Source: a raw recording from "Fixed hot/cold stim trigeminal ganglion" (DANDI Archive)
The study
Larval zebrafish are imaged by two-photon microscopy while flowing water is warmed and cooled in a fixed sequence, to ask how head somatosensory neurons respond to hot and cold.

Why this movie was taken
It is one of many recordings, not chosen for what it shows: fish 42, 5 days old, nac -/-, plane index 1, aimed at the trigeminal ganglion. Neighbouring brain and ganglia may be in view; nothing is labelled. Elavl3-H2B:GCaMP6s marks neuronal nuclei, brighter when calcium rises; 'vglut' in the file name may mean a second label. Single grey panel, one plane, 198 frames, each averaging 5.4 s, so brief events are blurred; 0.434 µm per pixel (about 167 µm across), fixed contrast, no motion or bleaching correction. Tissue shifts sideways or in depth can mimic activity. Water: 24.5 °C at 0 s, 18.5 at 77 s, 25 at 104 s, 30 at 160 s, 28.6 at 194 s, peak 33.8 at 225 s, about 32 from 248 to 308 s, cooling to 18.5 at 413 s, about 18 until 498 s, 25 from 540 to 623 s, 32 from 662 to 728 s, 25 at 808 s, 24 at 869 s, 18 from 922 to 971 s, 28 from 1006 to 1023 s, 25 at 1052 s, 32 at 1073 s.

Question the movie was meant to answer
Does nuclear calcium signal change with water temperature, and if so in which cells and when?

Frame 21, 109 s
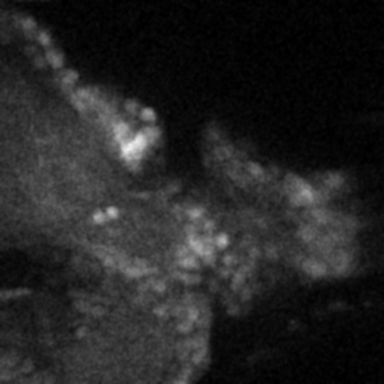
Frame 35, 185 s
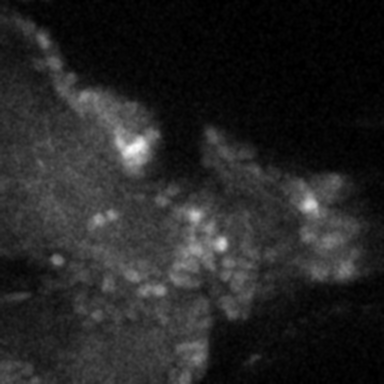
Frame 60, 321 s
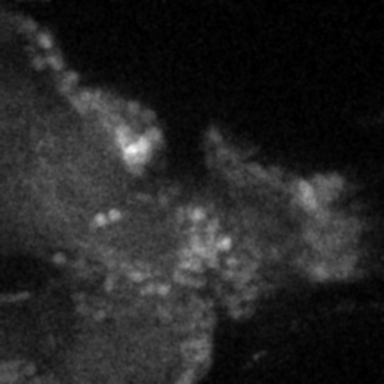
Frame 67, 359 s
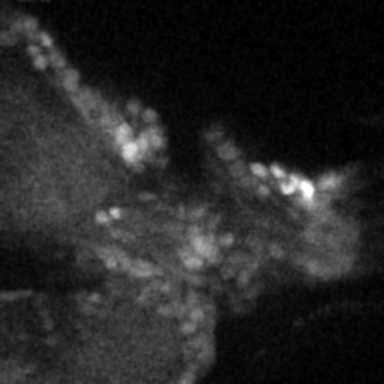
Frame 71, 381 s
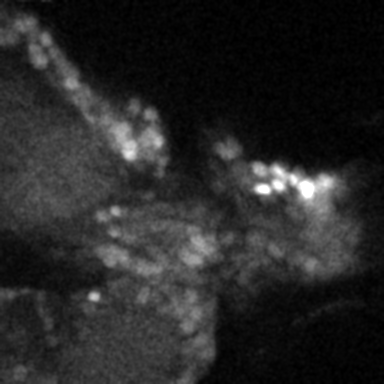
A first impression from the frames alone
Similar cooling from about 24 to 18 °C recruits far more edge neurons late in the recording than at the start. Frames: during the first cooling (60-87 s) about four separate edge nuclei are bright. By 915-931 s, over a similar temperature range, a crowded lattice of clearly more nuclei is bright, and the outer cell looks saturated. Background: 24.5 to 18.5 °C by 77 s, and 24 to 18 °C between 869 and 922 s. Inference: the response may depend on thermal history, for example sensitised skin endings after heat and earlier cold, or a lower set point. A faster ramp or a different depth is the simpler alternative. The notes describe each response but do not compare them as a test of history.

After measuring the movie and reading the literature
Stronger late cold response, in one plane only
In this recording 14 of 16 cold-responsive head sensory nuclei were active when the water was cooled to 18 °C late in the session, against 4 of 16 in the first cooling, but none of the five other recordings opened showed a clear matching increase, so lasting sensitisation by earlier heat or cold is not supported.

The tests that went against sensitisation come first. All five other movies had nearly the same temperature sequence, and none shows a clear late increase: early/late active nuclei were 4/3 of 14, 5/6 of 16 and 4/3 of 15 in other planes of this fish, 4/8 of 19 in fish 80 (partly a one-frame flash) and 20/16 of 35 in fish 98. The decisive experiment, identical ramps with and without heat, is not in the data. Ganglion depth was not measured directly.

What is seen is real in this movie. At the trigeminal edge, 4 of 16 cold-responsive nuclei are active in the first cooling and 14 of 16 in the late one, in equal windows (p = 0.029, uncorrected, nuclei not independent). Spot counts agree, 5 versus 12. On a looser threshold nearly the same nuclei respond, 13 versus 14 of 17, so mainly the strength changes. Five or six of eight or nine late-only nuclei had already answered the middle cooling.

The simple alternatives offered by the first reader do not carry it. Rates match, 0.113 and 0.106 °C/s. The forebrain strip shows a constant match to early frames, 0.92-0.94, and in-plane movement is ordinary, although slow depth drift with temperature remains possible in the ganglion. Clipping of the outer cell affects its amplitude, not the count. Averaging and display are the same for both ramps.

The best reading is variation particular to this run. Much of the increase comes over frames 168-171, when up to 11 of 16 nuclei rise together, and one nucleus outside the ganglion lights only then in the whole movie. A brief animal-wide event would fit but is untested; no jerk was detected, and the middle cooling also has collective rises of up to 7 of 16. Near 19.7 °C the two ramps look equal at one threshold (4 versus 5) but not another (3 versus 9), so timing does not settle the cause.

The ramps also differ in context. The late one ends a descent from 31.8 °C, with the ganglion already raised 41-48% near 25 °C. In six of six movies the middle cooling from 32 °C recruits at least as many nuclei as the first, as expected of graded coding. Two results support a history effect weakly: plane 0 rose from 1 to 6 and fish 80 from 1 to 3 on a different measure.

The record has no such comparison. Nearest opened work is on Drosophila cold neurons: graded, variable recruitment is known, and TRPM8 repetition effects described are desensitisation. What is left as new is small: an uneven repeat in one plane.

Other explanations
1. Different thermal context without lasting sensitisation (about 20% as main cause): the late ramp ends a descent from 31.8 °C. For: ganglion mean already 1.41-1.48 of baseline at frames 150-156 and 1.21 at 160, against about 1.17 early; the middle cooling from 32 °C recruits at least as many nuclei as the early one in 6 of 6 movies. Against: the same context in the five other movies gave no clear increase; in main the late count matches or exceeds the middle one (14 versus 13; 12 versus 9).

2. Optical depth (about 12%). For: slow drift follows temperature, and the ganglion may tilt differently from the brain, which was not measured. Against: forebrain-strip match 0.92-0.94, no step.

3. Early ramp cut off by rewarming while late cold is held. Partly plausible for sustaining the response; in main 9 ROIs were still rising at frame 15 on one measure. Against as sole cause: 14 versus 3 active at the same nominal 18.5-18.6 °C, before the hold. Water-to-skin lag is unknown. About 3%.

4. Lasting sensitisation or set-point shift (about 5%). For: main, and plane 0 on one measure (1→6). Against: planes 2 and 5, fish 98 and plane 0 on the equal-window test. The record does not say in which order planes were taken; if by index, plane 1's first cooling already followed a full hot/cold run.

5. Faster late ramp: rejected.

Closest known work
Nearest opened: PMC9358291 (passages), Drosophila larval CIII cold neurons: firing encodes rate and magnitude of cooling, half-activation temperatures vary from 26 to 10 °C among cells. Same: graded, cell-to-cell variable cold recruitment, including slow ramps of 0.1 °C/s. Different: insect, spikes; passages read do not compare matched ramps before and after heat. 
PMC10301734 (opened, passages): TRPM8 review, calcium-dependent desensitisation by cold or menthol; opposite direction, channel level. 
PMC8456632 (opened, passages): larval zebrafish behaviour at 18-33 °C; no neural recording in the passages read. 
PMC6908618 (abstract only): TRPV1 raises cold firing of mouse corneal TRPM8 fibres; not a heat-history test. 
PMC7352406 (abstract only): protein kinase C lowers TRPM8 function in mouse trigeminal cold neurons.
Left as new: only an uneven repeat-to-repeat cold response in one plane of one larval zebrafish.

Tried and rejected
Abrupt depth shift at frame 169: not supported; the correlation drop was confined to the box holding an activating nucleus. Faster ramp: rejected. Duplicated frames: none consecutive; saturation affects amplitude of the outer cell only in part. A first claim that the two ramps are alike at 19.7 °C was withdrawn as threshold-dependent (4 versus 5, or 3 versus 9). The idea that the collective step is unique was weakened by similar rises in the middle cooling. The first 'median change near zero' included silent ROIs, so it was repeated on cold-responsive nuclei only. Fish 80 blob maximum of 11 is a one-frame flash. The first registration attempt failed from a script error.
Processing: the stills are excerpts, but all 198 frames were measured. Averaging 5.4 s, display gamma and clipping apply equally to both ramps and could hide brief events or cap amplitudes, but could not create the count difference by themselves. Single-plane sampling of drifting tissue could contribute.

